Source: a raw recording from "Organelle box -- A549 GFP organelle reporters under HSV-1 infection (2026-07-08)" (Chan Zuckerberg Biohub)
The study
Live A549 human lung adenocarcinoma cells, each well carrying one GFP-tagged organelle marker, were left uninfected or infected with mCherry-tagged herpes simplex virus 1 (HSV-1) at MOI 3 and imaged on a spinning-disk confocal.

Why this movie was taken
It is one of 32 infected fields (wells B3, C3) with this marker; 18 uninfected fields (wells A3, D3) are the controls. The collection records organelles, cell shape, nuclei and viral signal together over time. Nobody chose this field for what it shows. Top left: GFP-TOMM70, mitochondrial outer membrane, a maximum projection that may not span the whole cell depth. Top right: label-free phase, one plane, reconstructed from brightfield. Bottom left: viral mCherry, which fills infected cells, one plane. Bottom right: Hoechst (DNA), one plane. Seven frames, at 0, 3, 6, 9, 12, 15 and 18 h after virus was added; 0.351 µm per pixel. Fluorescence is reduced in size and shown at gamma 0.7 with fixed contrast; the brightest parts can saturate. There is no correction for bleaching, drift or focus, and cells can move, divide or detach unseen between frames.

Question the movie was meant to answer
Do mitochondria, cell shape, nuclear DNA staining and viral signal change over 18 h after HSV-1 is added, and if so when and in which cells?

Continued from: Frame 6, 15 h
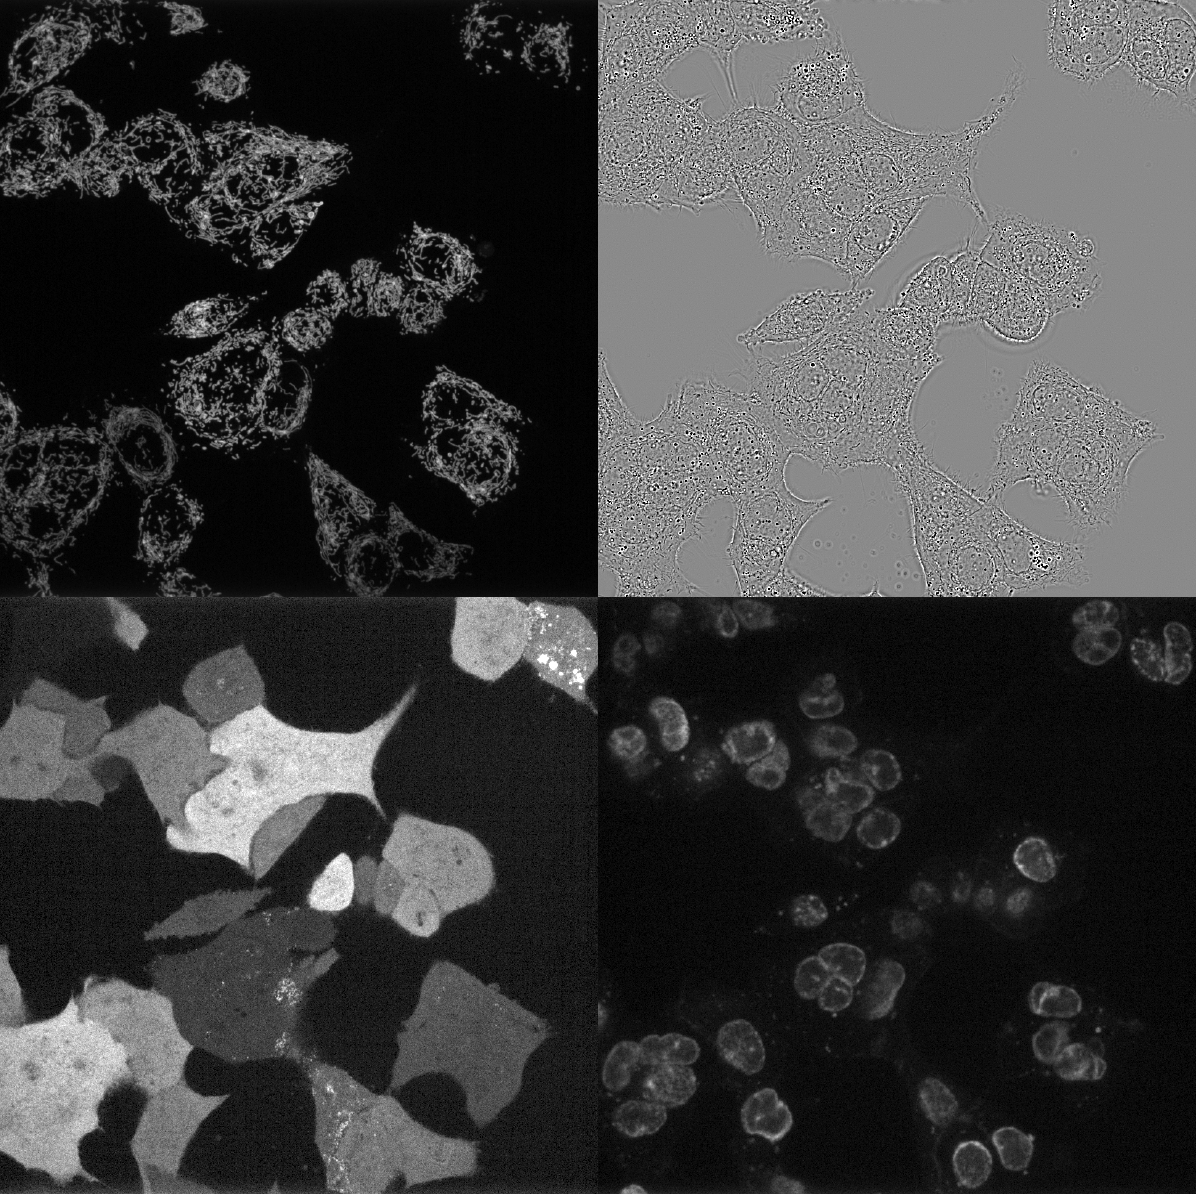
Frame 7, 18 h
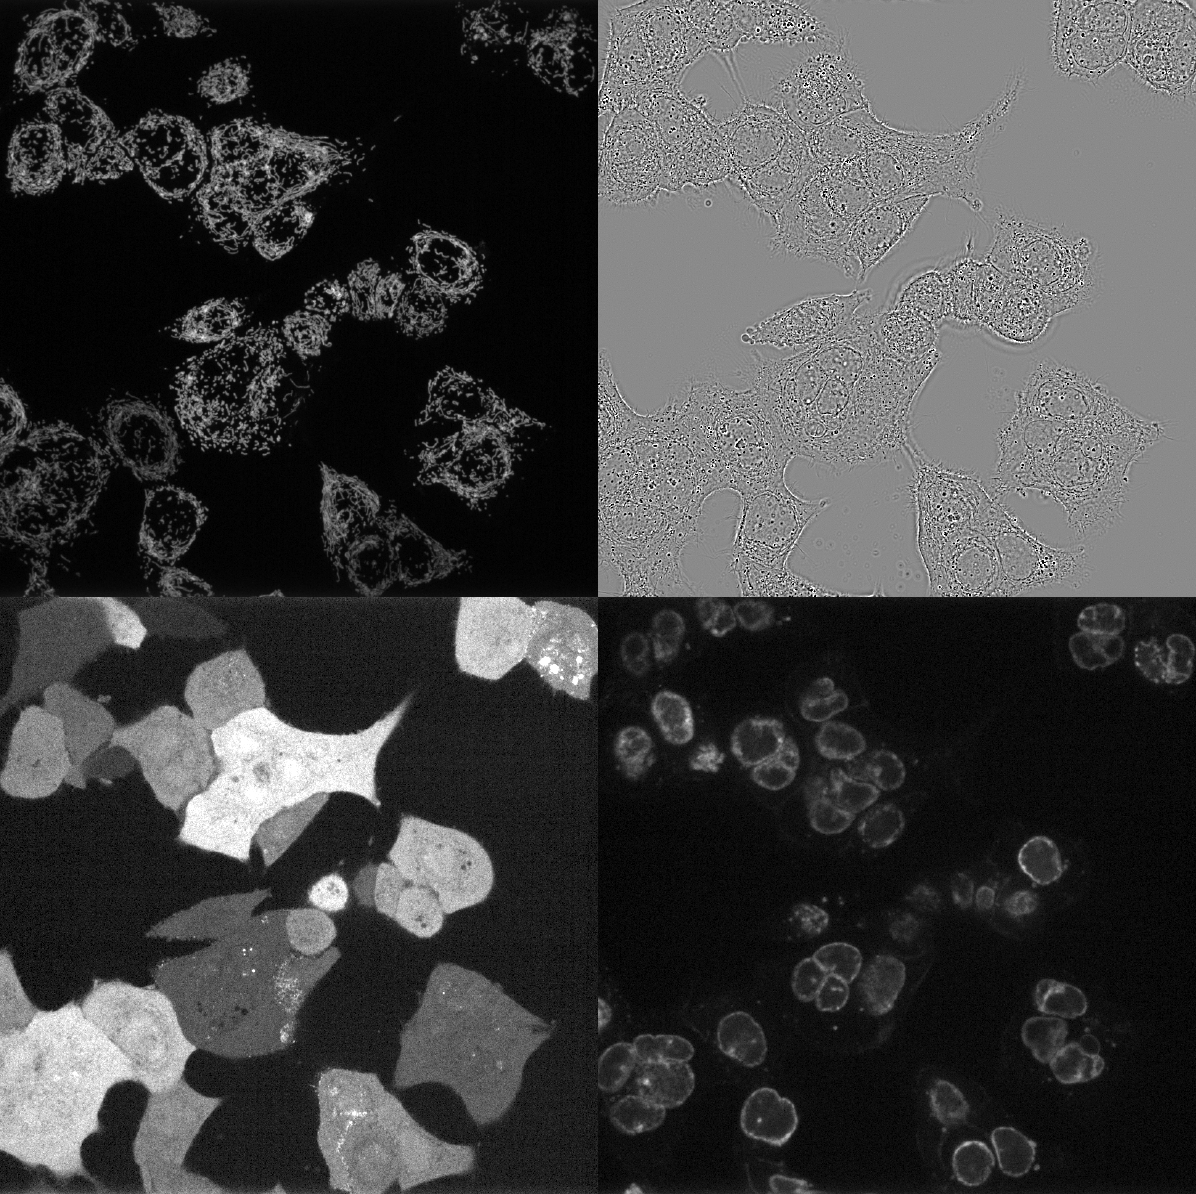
Late infection is now reshaping some cells while viral expression keeps climbing. The very bright small cell of the central cluster has contracted from a wedge into a ball with dark, mCherry-excluding vacuoles, probably losing adhesion or dying. A small cell bordering the trinucleate cell has jumped from faint to moderate mCherry; at the upper left edge one cell has risen from barely detectable and another has just become detectable. In the spiky patch, mCherry is now brighter over several nuclei than in the surrounding cytoplasm.

The trinucleate cell stays continuous with its neighbour, and the neighbour's looped mitochondrial network is reduced to a few threads, strengthening the case for fusion. Mitochondria there are now short, scattered pieces, continuing a shortening already visible at 12 h and probably reflecting fission. The change is not confined to this cell: across the field, mean connected length is roughly a quarter to two fifths below its 9 h value, depending on how it is measured, while uninfected fields changed by about a tenth or less. Some threads remain, several gathered into rings around nuclei, so cells differ in extent rather than direction.

Hoechst rims persist in most nuclei, and several rimmed nuclei have grown. One nucleus in the upper island now looks compact and clumped, perhaps condensing or simply entering focus. Most cells remain attached at 18 h.

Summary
HSV-1 takes over these A549 cells asynchronously. Known biology has viral genomes entering nuclei, expressing genes in waves and building replication compartments that displace host chromatin. No cell showed mCherry at 0 or 3 h, while cells migrated, reshaped and probably divided. Weak mCherry appeared in a minority by 6 h and in most cells by 9 h, then kept rising to 18 h, with late starters such as the trinucleate cell at 12 h. Between 3 and 9 h cells retracted, covering 70% and then 59% of the field, while uninfected fields kept spreading. Hoechst-rich rims around darker interiors, consistent with replication compartments, were clear in some nuclei by 9 h and in most by 18 h. TOMM70-marked mitochondria stayed largely threadlike to 9 h, then shortened across the field from 12 h, most completely in the trinucleate cell. Some neighbours had probably fused by 9 h and others by 15 h. One very bright cell rounded by 18 h, but most stayed attached.

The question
This movie, read beside three uninfected and two other infected fields, answers the question largely at field level. Viral signal is the clearest: absent at 0–3 h, patchy at 6 h, widespread at 9 h, very uneven at 18 h and absent in uninfected fields. Cell shape changes early: retraction at 3–9 h, also in mCherry-dark cells, recurs in the other infected fields and not in uninfected ones. Probable fusion (9–18 h) and late rounding (18 h) follow. Nuclear DNA staining forms rims from 9 h, including in weakly mCherry-positive cells. It dims in all fields, but by 9 h to about 30% of its start here against 54–64% in uninfected fields, so infection probably adds to bleaching and dye loss. Nuclear counts rose by about 35–85% in uninfected fields but not in infected ones, suggesting division stopped. Mitochondria shorten after 9 h in all three infected fields and little in uninfected ones, though the extent differs between cells. Three-hour gaps and few wells prevent precise timing or proof of cause in a single cell.

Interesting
1. Reporter level and nuclear stage are uncoupled. The right-hand island, faintly positive at 6 h with rims at 9 h, is still at least fourfold dimmer than the spiky patch at 18 h, while the trinucleate cell's neighbour, mCherry-positive by 9 h, still lacks a clear rim at 18 h, even though it seems to share cytoplasm with three rimmed nuclei. Genome dose or host state could set them separately, nucleus by nucleus. Moderately sure; test with ICP8 staining and viral genome FISH in the same cells.

2. A lobed nucleus in a small cell of the lower-left island becomes larger and rounder between 6 and 18 h as its rim clears, its one-plane area rising by about 70%; several other rimmed nuclei also grow, while median nuclear area in uninfected fields changes by about a fifth or less. Expanding compartments could inflate the nucleus, as nuclear swelling after 8 h in infected Vero cells suggests [PMC6832731]. Moderately sure, since focus affects one-plane outlines; test with three-dimensional volumes and a viral polymerase inhibitor.

3. The trinucleate cell's mitochondria shorten by 12 h, before its mCherry merges with its neighbour's at 15 h, so that merging probably does not trigger the shortening. The field-wide switch from threads to pieces after 9 h fits reports of elongated mitochondria at 8–12 h [PMC11045090] and fragmentation by 18 h [PMC8609356] in other HSV-1-infected cells. Moderately sure of the order, less of the cause; test with faster imaging, a membrane marker and Drp1 inhibition.

